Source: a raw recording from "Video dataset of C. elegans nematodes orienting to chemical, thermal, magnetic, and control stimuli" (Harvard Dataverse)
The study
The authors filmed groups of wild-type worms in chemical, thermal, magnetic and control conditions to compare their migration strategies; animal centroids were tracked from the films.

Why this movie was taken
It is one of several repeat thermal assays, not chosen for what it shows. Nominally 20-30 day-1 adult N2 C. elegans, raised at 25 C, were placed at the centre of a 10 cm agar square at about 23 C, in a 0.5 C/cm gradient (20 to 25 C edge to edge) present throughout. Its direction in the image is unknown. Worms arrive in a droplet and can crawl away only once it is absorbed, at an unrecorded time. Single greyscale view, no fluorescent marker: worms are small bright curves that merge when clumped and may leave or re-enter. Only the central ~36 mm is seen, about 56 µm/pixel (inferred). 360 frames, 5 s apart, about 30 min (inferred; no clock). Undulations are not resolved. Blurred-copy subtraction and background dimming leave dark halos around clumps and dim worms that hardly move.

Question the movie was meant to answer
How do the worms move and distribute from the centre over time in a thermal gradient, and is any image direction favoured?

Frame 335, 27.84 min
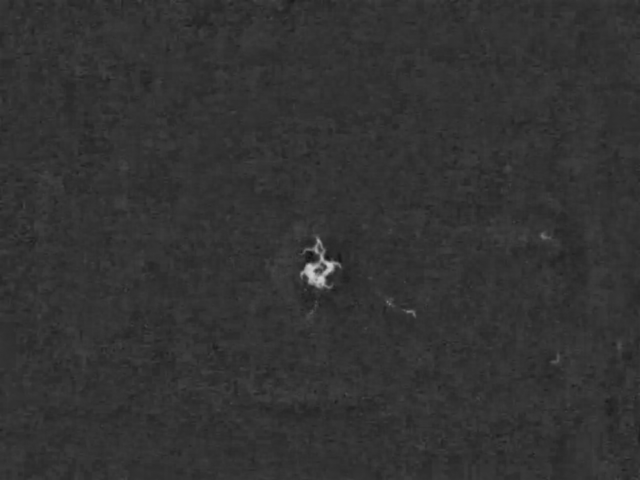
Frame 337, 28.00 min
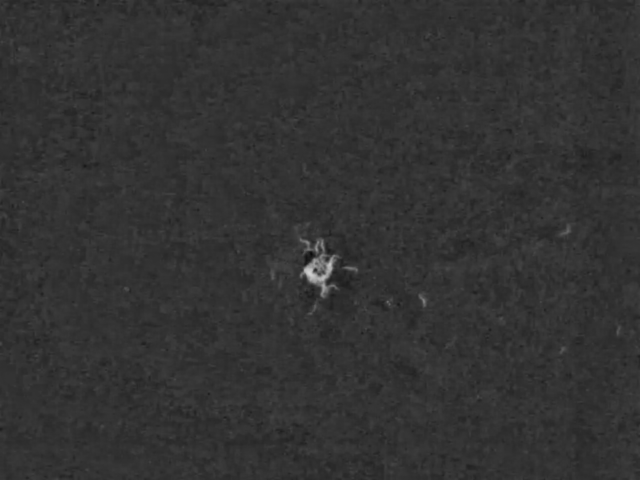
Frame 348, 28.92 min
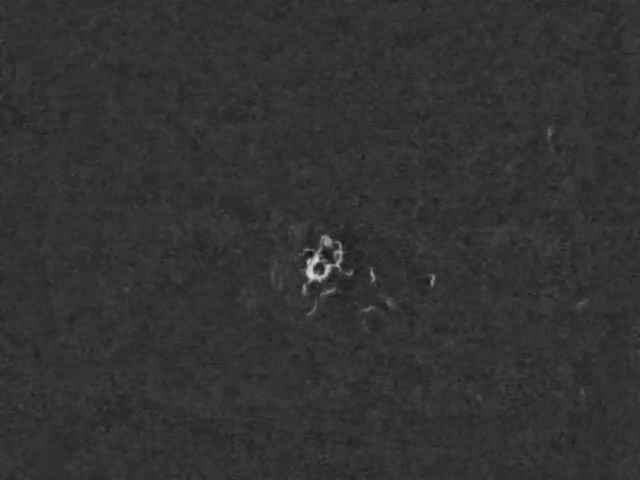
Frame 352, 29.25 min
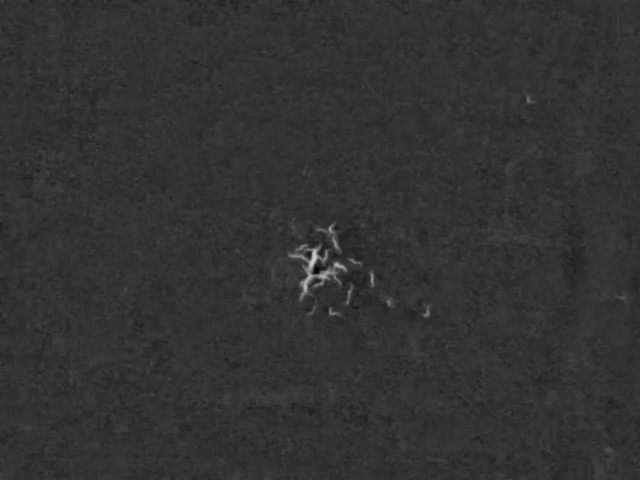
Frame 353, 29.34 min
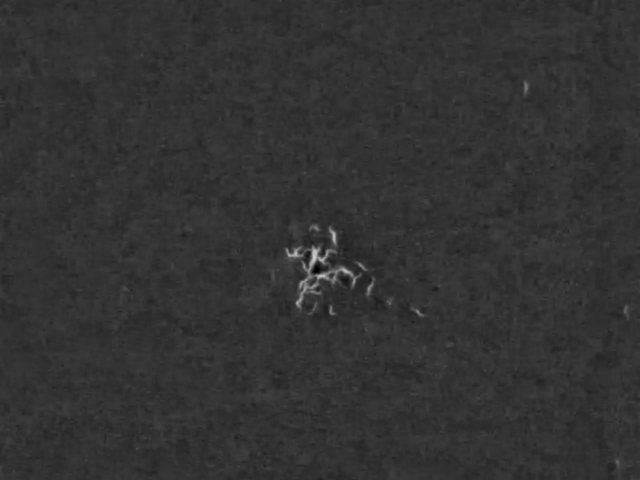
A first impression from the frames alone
Clump breaks up abruptly after about 28 min of reversible loosening. Seen: the core opens to a ring at 27.84 min, to linked loops at 28.92 min and to a sprawl at 29.25 min, and worms come clear on several sides by 29.67-29.92 min. Earlier openings (14, 18.6 and 20.5-21.3 min) mostly closed again, so this looks more like a threshold than a steady rate. Inference: shared liquid or entanglement may hold worms cooperatively, so that each release weakens the hold on the rest. A gradual loss of liquid, a sudden disturbance or a change in worm activity could also do this. The film ends before it is clear whether the opening lasts.

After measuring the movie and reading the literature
Wet worm clump opens late and quickly
In one of six films examined, a clump of worms spread out within about a minute near the end of half an hour, but the number of worms actually leaving did not jump, the cause could not be tested, and a background disturbance in the film began at about the same moment.

Two tests a threshold needs went against it or could not be run. Counted departures in thermal film 8 do not burst at the end (busiest 90 s at 20.6 min, p = 0.32), and escape per remaining worm cannot be measured because bodies overlap. The liquid cannot be seen.

What is real is a rapid spreading in 1 of 6 films. The clump opens to a ring, loops and a sprawl between frames 335 and 354. Area 25-70 px from its centre climbs from about 2 to 16 worm-equivalents, with a 10-90% time near one minute. This one-minute rise is 3.0-4.7 times the next largest across ring sizes and with a moving centre. Earlier openings closed. The camera did not move. Overlap and processing may enlarge the rise, but worms visibly move outward. The film also begins spread and gathers by about 12 min, which the first reader omitted.

None of 5 other films has so dominant a step. Diacetyl film 9 comes nearest at 1.8-2.6 times, and its spread partly subsides. All 5 loosen at some time, including 2 no-stimulus controls, so no gradient is required; control 8 loosens gradually from about 8 min, which does not fit a long hold.

The timing has a companion. Background fluctuations near the right edge occur within frames 2-67 and return within 330-354, as the clump opens. Light, a shadow or a person nearby could have stirred the worms; compression may contribute. Similar events earlier in this film and in thermal films 4 and 5 were followed by no consistent opening, diacetyl film 9 opened without one, and free worms did not speed up.

The most plausible cause is loss of the last carrier liquid, perhaps with a nudge. It is inferred, not tested. The record says worms can leave only once the drop is absorbed, and the nearest paper opened, from the same laboratory, frees worms by wicking the drop; another group does likewise. Capillary cohesion in C. elegans aggregates has been discussed, and fast untangling is known in blackworms. The preprint could not be read.

A cooperative release remains possible for film 8 alone. One drop letting go of everyone together would give the same curve, and the film stops about 30 s after the rise with a core still in place. What remains is a description of one clump spreading, useful mainly as a caution: clumps loosen at different minutes on different plates, so films should not be compared on one clock.

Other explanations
1. External disturbance (light, shadow, vibration) hastened it: about 30% as contributor, under 10% as sole cause. For: background fluctuation returns at 330-354 as the opening starts at 335-336; the 90-s rises after frames 334 and 338 are at the 97th and 99th percentile of that film. Against: earlier events in TTX8 gave 12th-92nd percentile changes, TTX4 29th-82nd, TTX5 0-41st, CTRL8 51st (clumps may still have been wet early on); CTX9 and TTX4 opened without one at that time; already free worms did not speed up. The late percentiles are circular, since they contain the event itself, and the fluctuation may partly be compression. 2. Ordinary roaming and a steady exit rate with chance clustering (about 25%): supported by the crossing test in TTX8 (p = 0.32) and CTX9 (p = 0.43); not by the fourfold area step. Exits cluster over the whole film in TTX4, TTX5, CTRL8 and CTRL1 (p at most 0.005), but that tests against a rate constant from time 0 and mostly reflects the early hold; within the last 15 min p = 0.002, 0.039, 0.149 and 0.049. 3. Cooperative hold (about 10%): the accelerating area fits, but simultaneous release by one drop gives the same curve, and 0 of 5 other films match. 4. Change in worm activity (about 10%): turnover in the clump rises from 0.2 to 0.5, which opening alone would cause. 5. Imaging artefact as whole cause (under 3%). Rivals overlap, so figures do not sum to 100%.

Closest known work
Nearest opened: PMC4525075 (passages): same laboratory's assay; worms in a 1 ul drop are released by wicking the liquid, so liquid is the restraint. Differs: release is by hand, not timed. PMC9985618 (opened, passages): same release by draining drops. PMC7202895 (opened, passages): C. elegans aggregates; capillary meniscus discussed as a naive cause, bacteria and oxygen held primary; thousands of worms on food. PMC10523214 (opened, passages): blackworm blobs tangle slowly and untangle in milliseconds; different animal and mechanism. PMC4445038 (search abstract only): starved larvae aggregate. Left as new: only a timed description of one clump spreading.

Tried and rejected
Whole-frame component counts failed in CTRL1 and CTX9 because grid lines were segmented; a grid-masked ring measure replaced them, though masks still cut worms there, so CTX9 worm units (72 px) are unreliable. Largest area and hole area fluctuate too much. Logistic fits landed on downward steps in TTX5, CTRL8 and CTX9 and were discarded. Plate jolt: none. Free-worm speed jump: none. Exit burst in TTX8: none. Disturbance-triggered opening across films: no consistent effect. Escape per remaining worm could not be computed, because overlap hides the core count. Projection check: seen from above, overlapping bodies hide each other, so unstacking alone raises visible area; dimming of static worms and halos from blurred-copy subtraction could exaggerate the rise. These may inflate its size, but the worms themselves visibly move outward, so they do not create it. Whole film used, not an excerpt, but it ends about 30 s after the rise.

